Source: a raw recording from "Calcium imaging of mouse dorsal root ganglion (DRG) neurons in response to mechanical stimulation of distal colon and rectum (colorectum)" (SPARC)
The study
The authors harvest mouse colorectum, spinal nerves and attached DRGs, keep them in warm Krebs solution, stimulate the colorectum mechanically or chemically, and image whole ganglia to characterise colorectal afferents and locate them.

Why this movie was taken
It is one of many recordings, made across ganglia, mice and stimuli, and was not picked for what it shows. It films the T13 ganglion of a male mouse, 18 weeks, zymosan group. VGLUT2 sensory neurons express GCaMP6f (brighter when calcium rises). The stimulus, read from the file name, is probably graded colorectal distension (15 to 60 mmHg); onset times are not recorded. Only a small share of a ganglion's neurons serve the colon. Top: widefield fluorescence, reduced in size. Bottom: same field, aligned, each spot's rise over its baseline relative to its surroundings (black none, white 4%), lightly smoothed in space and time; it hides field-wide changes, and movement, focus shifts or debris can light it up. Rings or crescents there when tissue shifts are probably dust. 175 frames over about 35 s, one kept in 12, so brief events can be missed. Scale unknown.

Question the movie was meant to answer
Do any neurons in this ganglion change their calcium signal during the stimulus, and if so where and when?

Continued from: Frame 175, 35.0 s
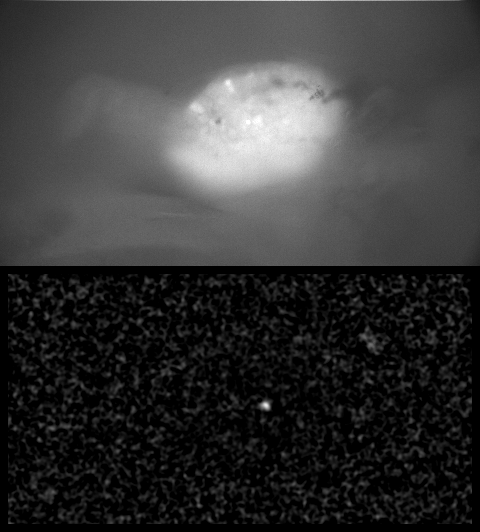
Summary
T13 sensory neurons carry signals from the periphery toward the cord. When spikes invade a soma, calcium channels open and GCaMP6f brightens; clearance then dims it. Most neurons, including the bright upper-left somata, showed no convincing response. Weak, brief spots came earlier: a deep neuron on the right at about 2.5 s, another near the centre at 3.0 to 3.6 and 5.4 to 6.6 s, and a left-centre neuron at 11.5 to 14.5 s. Two central neurons flickered between 5.6 and 11 s, then responded clearly. The lower rose from 13.7 s to about 2%, fell from 17 s and lingered faintly until about 26 s. The upper rose from 15.1 s, peaked near 3.5% at 16.1 s and was nearly gone by 18.1 s, with weak returns at 18.5, 19.7 and 27.2 s. A third neuron, below and right of them, brightened at 13.1 to 15.3 s and from 32.4 s to the end; a deep lower-left neuron may have responded at 18.5 to 22.5 s. The ganglion was displaced slightly from about 13.9 to 17 s, more at 19 to 23.5 s, and most at 25.3 to 30 s. The arches at those times are moving tissue against stationary dust.

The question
Yes for calcium changes; their link to the stimulus is unproven. The two central neurons changed between 13.7 and 19 s (16.3 s frame), fixed in place with different onsets and decays. The third site (35.0 s frame) is very probably a neuron: a displacement arch lies there at 21.9 and 27.2 s, but in a shear-flow recording of this same field the same spot rose and fell from 11 to 19 s with the ganglion nearly still. The two central neurons were silent in that recording. Onset times are not recorded, but the displacements may mark pressure steps. Two other recordings labelled as distension, one from this ganglion, moved in four episodes at similar times (near 7, 14, 19 and 26 s); two shear recordings of this ganglion had no such series. A published protocol in a similar preparation used four 5-s steps of 15 to 60 mmHg (PMC6513768). On that reading the central responses fall in the second step. The movie alone cannot show that any neuron serves the colon.

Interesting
1. The two central neurons kept different time courses, one steep and brief, the other slower and longer, and both declined as the slight displacement ended near 17 s. Neither fired comparably during the larger displacements later, although muscular colorectal afferents usually respond to all higher pressures (PMC6513768). Adaptation, movement hiding the signal, gut contraction or spontaneous bursts could explain this. I am fairly sure of the time courses, not their cause. Repeated, logged pressure steps with single-fibre recordings would test it.

2. The ganglion moved farther in each successive episode and recoiled each time. Rising pressure pulling through the attached nerve is the likeliest source, because the shear recordings lack this series; it is still an inference. Filming gut and ganglion together while logging pressure, then relaxing gut muscle or cutting the nerve, would test it.

3. The third neuron fired in this recording and during the shear recording, ending here with a non-adapting plateau. It could be a shear-sensitive afferent, a spontaneously active cell, or one sensitised by zymosan. Confidence that it is a neuron is good; its class is a guess. Longer recordings with stimulus-free periods, with and without sodium channel block, and comparison with saline mice would separate these.

